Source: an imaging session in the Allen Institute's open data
# Some VGLUT3-lineage cells in motor cortex follow the tongue, while the cell chosen to earn water follows the spout

A mouse was asked to pull a water spout to its mouth using one cell in its motor cortex, and it succeeded 67 times in a row. Trial after trial, the chosen cell lit up just before the start tone, as a neuron preparing an action might. But that signal was not neural. The microscope image shifted by a few micrometres as the spout moved, the shift changed the cell's apparent brightness, and the brightness moved the spout.

Around this accidental loop, a real circuit was at work. Six cells switched on with licking, some at once and some more slowly. Two others appeared to stay active most of the time and paused together. Most of the rest seldom produced a large burst, though one episode of a few seconds recruited many of them. The water and the tone added almost nothing that licking did not already explain.

## The cells and the task

The cells were labelled through Slc17a8, the gene for the vesicular glutamate transporter VGLUT3. In the hippocampus, a VGLUT3 driver line mostly marks cholecystokinin (CCK) interneurons, which release glutamate alongside GABA. In neocortex it also marks some deep pyramidal neurons (Pelkey et al., 2020, eLife). This recording lay 150 µm deep in primary motor cortex, around the top of layer 2/3, so interneurons are the natural candidates. Their identity was not checked, however. The label can persist in cells that expressed the gene only during development, and some of the "cells" could be dendrites rising from below.

The experimenter picked 26 cells in a five-month-old male mouse. Their calcium indicator, XCaMP-G, was imaged 58 times a second, for about 100 seconds of rest and then nearly 15 minutes of task. Percent changes below are relative to a cell's usual fluorescence, and include some light from the surrounding tissue. Licks registered only when the tongue touched the spout.

Each trial began with a tone. Whenever one "conditioned" cell was brighter than a threshold, the spout advanced at a speed set by the excess. If it covered 7 mm within 10 seconds, a lick released water. The spout then stayed at the mouth for at least three seconds, until the conditioned cell briefly dimmed, and withdrew about 0.75 seconds before the next tone. It arrived on 70 of 76 trials, and the mouse collected 68 rewards. With excitatory neurons, mice learn within tens of trials to raise the conditioned cell's activity (Daie et al., 2026, bioRxiv preprint). This animal's earlier training is not recorded.

The numbered findings all come from this one session. Other work is cited by name, and the mechanisms are interpretations.

## 1. Licking recruits a fast group of cells and a slower one

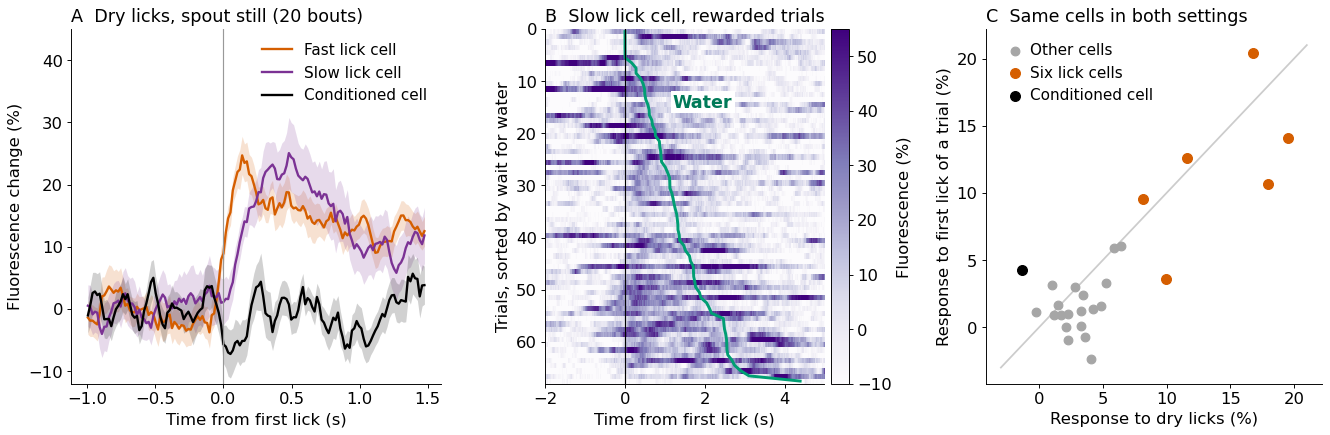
Between trials, the mouse sometimes began licking again at a motionless spout that delivered no new water. These 20 dry bouts separate the act of licking from the tone, the reward and the spout's travel.

Fourteen of the 26 cells brightened more at the start of these bouts than at random moments. Part of this was a rise of about 3% shared across the field, which could come from surrounding axons and dendrites. Six cells rose well above that background, by 8 to 20% over the first 0.6 seconds, each in at least 17 of the 20 bouts. Largely the same cells answered the first lick of ordinary trials: across all 26, response sizes in the two settings correlated at 0.84.

The six did not rise together in the dry bouts. Three peaked within 0.1 to 0.2 seconds of the first tongue contact, and the two strongest of these were halfway up within about 30 milliseconds. The other three peaked at 0.3 to 0.5 seconds. For the fast and slow cells in the figure, the fast cell's response was weighted earlier in about 15 of 20 bouts.

The slow cell was dependable in the task, rising around the first lick on 64 of 72 trials. There it had a head start, and was already up by 11% just before contact, perhaps because the tongue was reaching for a spout still out of range.

Sideways movement of the brain is too small to explain these responses. It amounted to an estimated 1 µm at the start of a bout, enough to change these cells by roughly 2%. Movement in depth is harder to exclude.

The fast cells rise so close to first contact that a copy of the motor command, feedback from the jaw or the touch of the spout could each be driving them. The slow cells may sum a sustained input or follow movements that accompany licking. The slow cell in the figure also produced 16 sharp rises during the rest period, when mouth movements were not logged, so it does not need the task. Movement-related activity would suit CCK interneurons, whose putative counterparts in visual cortex become more active when a mouse runs (Bugeon et al., 2022, Nature).

## 2. Water, the tone and the previous trial leave little mark

The mouse anticipated the water. On 62 of the 70 successful trials it was already licking before the spout finished its journey, typically 1.1 seconds early. This variable lead shows that the lick cells start with licking and do not wait for water.

Licking improved the prediction of activity on held-out trials in 14 cells, accounting by itself for up to 18% of a cell's variance. Neither the time of water delivery nor the tone added more than about 1.5% in any cell. Water explained 1.2% in the slow lick cell, which also tended to peak later when water came later. Responses could be hidden, since water always came with licking and the tone always followed the spout's withdrawal.

The recent past had little detectable effect either. Once slow drift across the session was allowed for, no cell's response to the first lick depended reliably on how long the previous trial had taken. Nor did it depend on how much the mouse had licked in that trial, or on the pause since the last lick, which mostly lasted 2 to 10 seconds.

VIP interneurons respond to reward and punishment across much of the cortex, motor cortex included (Szadai et al., 2022, eLife). Nothing comparable stood out here, although the water was never a surprise. The responsive cells in this sample appear to follow mainly what the animal is doing at the moment.

## 3. Two cells stay on, and pause together

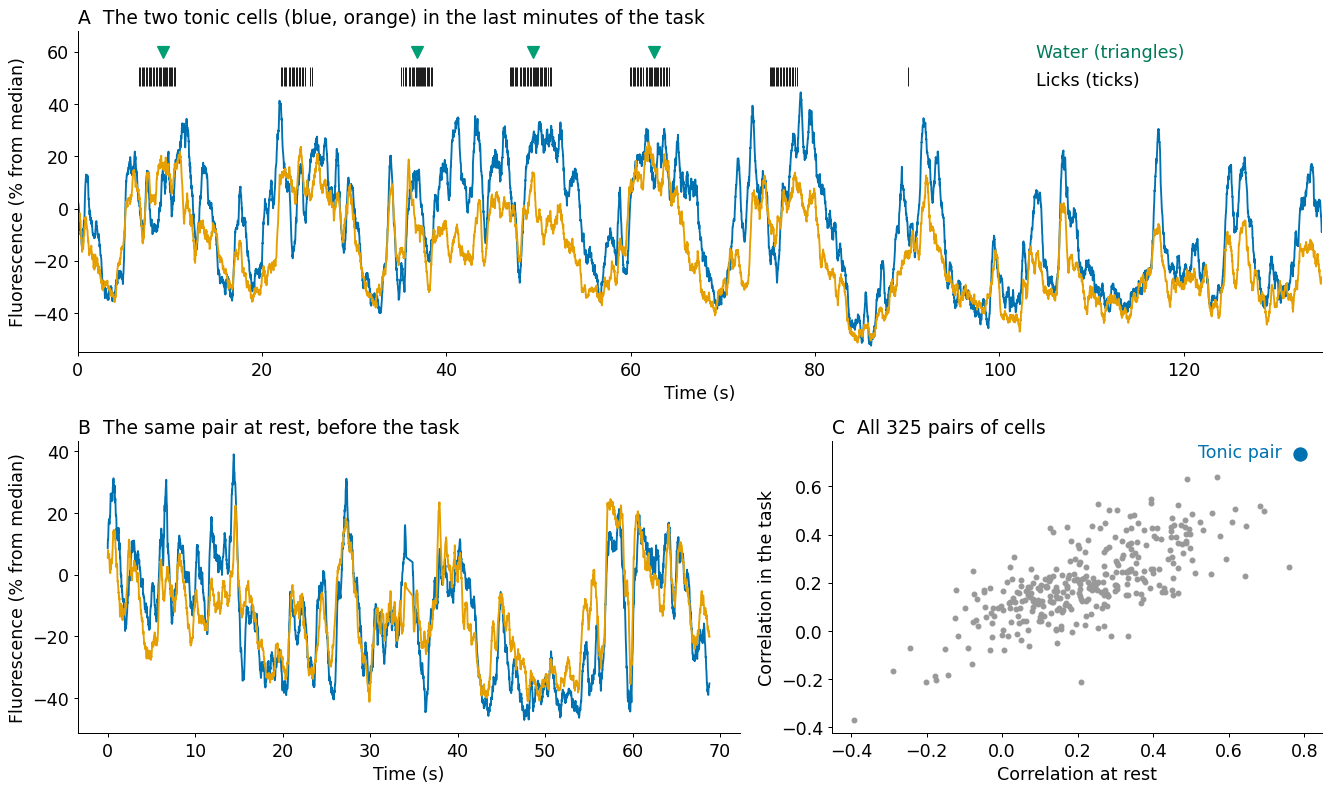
Most cells sat near a floor and occasionally jumped above it. Two behaved differently. Until they faded at the end of the session, their usual brightness was 59% and 46% above their dimmest levels, against about 24% for a typical cell. They were also the only two whose fluctuations in the task were not skewed upward. This is the expected signature of tonic, or sustained, firing broken by pauses.

They were the most tightly coupled of all 325 pairs. Their correlation was 0.73 in the task and 0.79 at rest, while the median pair in the task reached 0.19. It was still 0.69 after accounting for licking, image movement and the other 24 cells. The pair therefore shares something that the rest of the sample lacks. Their frame-to-frame noise was independent, so they are not one patch of image measured twice, although they could be two parts of one neuron.

Both were about 20% brighter during drinking than during the wait early in a trial, and the difference had the same sign on 55 and 53 of 58 trials. They also outlasted the movement. Half a second after the last lick of a bout, the six lick cells had fallen by 4 to 13%, whereas the tonic pair had not changed. By a second and a half, the pair had fallen by about 10%.

One of the two dipped by 8% at the first lick of a trial, and both were lower when the slow lick cell rose more (rank correlations of about −0.4 and −0.5). In the dry bouts, however, both brightened by about 5% and the relation reversed, so simple inhibition from the lick cells does not explain the dip.

My guess is that the pair belongs to a distinct subtype that follows a slow input related to arousal, perhaps with electrical coupling between the two. Interneurons of the same molecular type are known to fluctuate together more than those of different types (Bugeon et al., 2022). More broadly, the pattern of correlations among all pairs at rest resembled that in the task (0.72), so much of this organisation was present before the first trial. Shared background light may contribute to that resemblance.

## 4. Quiet cells spend a fifth of their large events in one episode

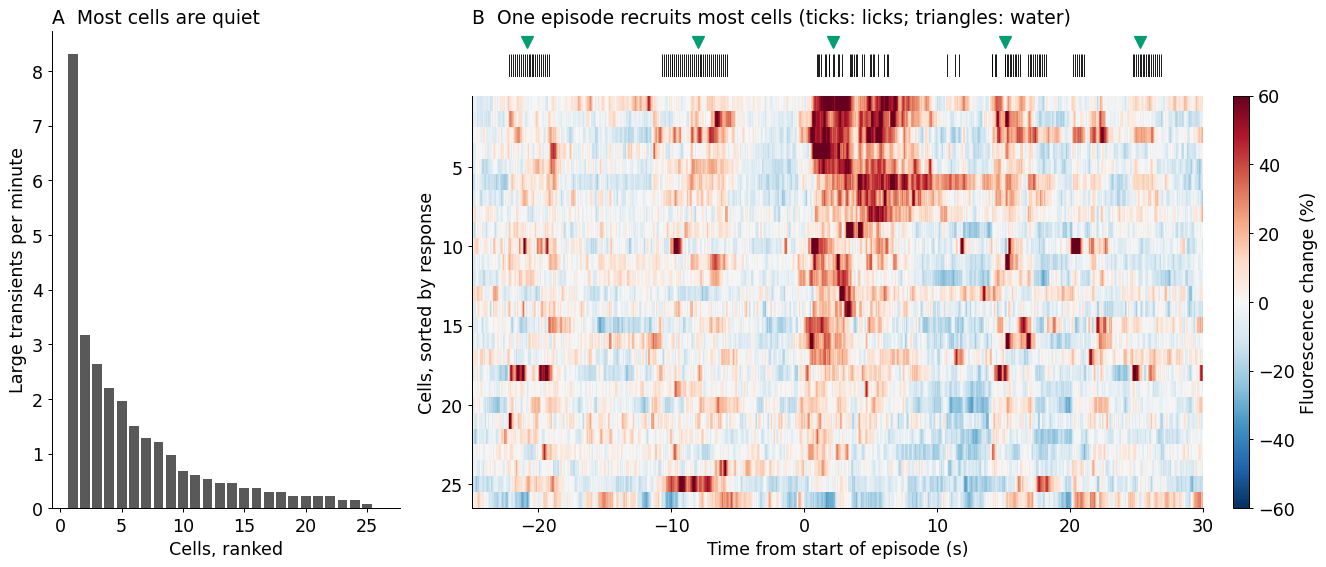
Large transients, meaning brief rises of at least 50%, were rare and unevenly shared. There were 379 in about 13 minutes, against only two drops of that size. The median cell produced 0.45 per minute, and the busiest, a fast lick cell, produced 8.3. Five cells accounted for 64% of them. A typical transient reached 67%, and the largest 165%.

They were also brief. In seven of the eight most active cells they fell to half height in 0.10 to 0.24 seconds. The slow lick cell took 0.4 to 0.5 seconds, which suggests longer bursts or slower calcium clearance. Single spikes probably go undetected, so these rates most likely describe bursts.

On the 59th trial, the population did something it did at no other time. Within ten seconds, 21 of the 26 cells rose well beyond their usual fluctuations. In a typical ten seconds six cells did so, and otherwise never more than 14. The 18 quietest cells produced 21% of all their large transients in this roughly 1% of the session. The image shifted by about 4 µm as the episode began, but cells joined at different moments over about six seconds, which a single jolt would not produce.

The mouse's behaviour changed too. Its steady rhythm of one lick every 0.15 seconds broke into contacts spaced anywhere from 0.04 to 0.56 seconds apart. Afterwards, 20 cells dimmed for several seconds, with a median change across the field of −10%.

A bout of grooming or struggling is the likeliest cause, followed by dilation of blood vessels or a shift in focus, but this was not checked against video. The quiet cells were evidently able to respond. They may serve movements or states that this task seldom calls for.

## 5. The conditioned cell's signal mostly reports a moving image

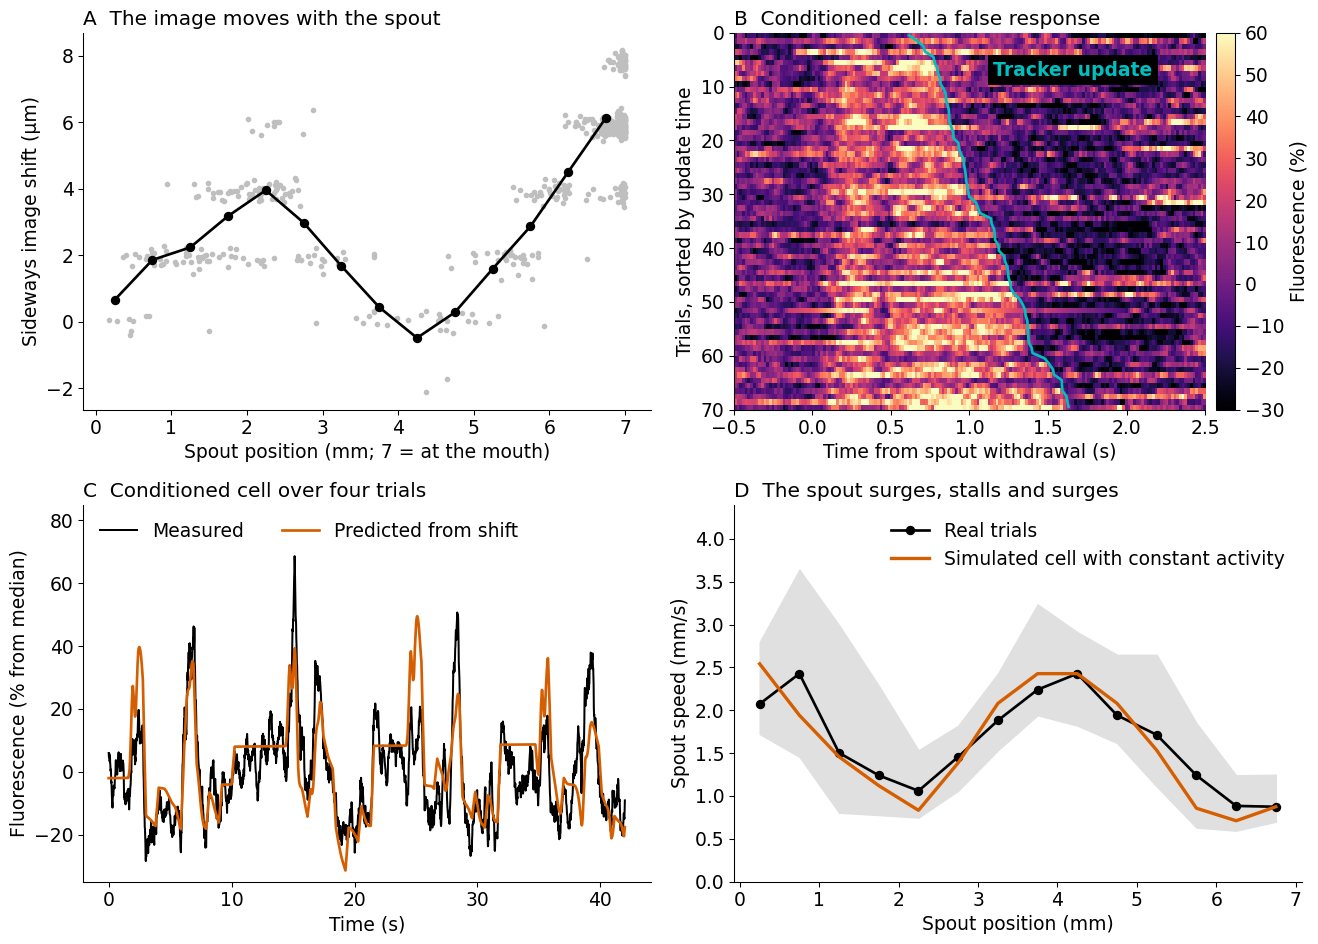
As the spout advanced, the image slid sideways, slid back and slid out again, over a range of about 7 µm. Spout position predicted 80% of the variance in this shift on held-out trials. The same pattern played in reverse during the half-second withdrawal, and it appeared on late trials with almost no tongue contact. A mechanical link between the spout's drive and the head or microscope is the probable cause.

The microscope's motion tracker moved its measuring outlines back onto the cells only about once a second. In between, the outlines were misplaced. Most cells were only mildly affected, but the conditioned cell changed by 13% for every 2 µm, against at most 5% for any other. Its outline probably lay on the edge of something bright.

This produced a convincing false response. The conditioned cell brightened on all of the first 71 withdrawals, just ahead of the tone, while 16 other cells dimmed. It rose by 25% on average from the dip that released the spout. The brightening ended whenever the tracker next updated, with a fall of 27% in a single 17-millisecond frame. Calcium does not clear that quickly, and a neuron has no access to the tracker's clock. Once displacement was accounted for, the response was gone.

Displacement explained 60% of the variance in the conditioned cell's signal during held-out trials. It also shaped the spout's journey. The spout set off at about 2.4 mm per second, slowed to 1.1 a third of the way along, surged back to 2.4 and finished at 0.9. A simulated cell with constant activity, subjected to the same shifts and tracker, reproduced this profile with a correlation of 0.93.

The cell was not inert. It produced 13 large transients that displacement did not explain. But its regular, trial-locked pattern came largely from the apparatus.

## 6. Success did not require the cell to do anything on cue

The image shift set the rhythm of the approach, but the cell's standing brightness supplied the push. It was above threshold 88% of the time during the run of 67 successes. It was no brighter during trials than while the spout waited at the mouth; on average it was 3% dimmer.

After 15 trials the spout was made about 40% less responsive, and the median journey lengthened from 2.5 seconds to just over 5. Even then, the cell's signal taken from random starting moments would have delivered the spout every time, in a median of 4.8 seconds against the real 5.3. Its signal from the rest period, before any reward, would have succeeded on 71% of attempts, though typically taking 8.5 seconds. The cell was 16% brighter in the task than at rest, but much of that rise was shared, since the median cell gained 11%.

There was one hint of adaptation. Between trials 16–25 and 31–40, journeys shortened from 5.9 to 5.1 seconds and the cell brightened by about 7%, the third largest rise in the field. By trials 53–62, however, journeys were back to 5.7 seconds, and the overall trend was not reliable.

Learning of this kind presumably needs rewards that depend on what the neuron does. Here rewards came almost regardless, and much of the moment-to-moment feedback reflected the spout's own position. The session therefore leaves open whether VGLUT3-lineage cells can be brought under voluntary control.

## 7. A modest fade ended the run

Over trials 63 to 71 the conditioned cell became 12% dimmer than in trials 46 to 62, and journeys lengthened to 8 seconds. On the last five trials it was 24% dimmer, and all five failed. Only the excess over threshold moved the spout, so losing a quarter of the brightness removed 71% of the drive.

The fade was uneven, which argues against uniform bleaching. By the last four trials the median cell had dimmed by only 5%, whereas the tonic pair had fallen by 15% and 27%, and the lick cells by 9 to 18%. Part of this simply reflects the end of drinking. During the wait early in each trial, the pair was 8% and 20% dimmer than before, and the conditioned cell 26%. The pair now rested near its floor and rose in separate bursts, reversing its earlier habit of staying on with pauses.

Waning thirst is one explanation. Licking after each reward had shortened from 3.4 seconds early in the session to 2.0 seconds late in it, and a falling arousal input could have lowered both the tonic pair and the conditioned cell. But the conditioned cell, the one most sensitive to displacement, began fading while the mouse still licked on every trial. This was a few trials after the large episode, which left the image slightly displaced. A small change in position or focus could have started the decline. The spout then stayed largely out of reach, and the loss of licking could itself have quietened the pair. This recording cannot separate the two accounts.

## What this suggests about the circuit

In this mouse, superficial VGLUT3-lineage cells were not one functional class. Some marked the start of licking, a coupled pair held a slower state that outlasted it, and many burst only rarely. If they are CCK interneurons, they would give nearby pyramidal cells inhibition on several timescales, perhaps tied more closely to the animal's actions than to their outcome. Testing that idea requires identifying the cells, sometimes withholding the water, and watching the face and body while they fire.

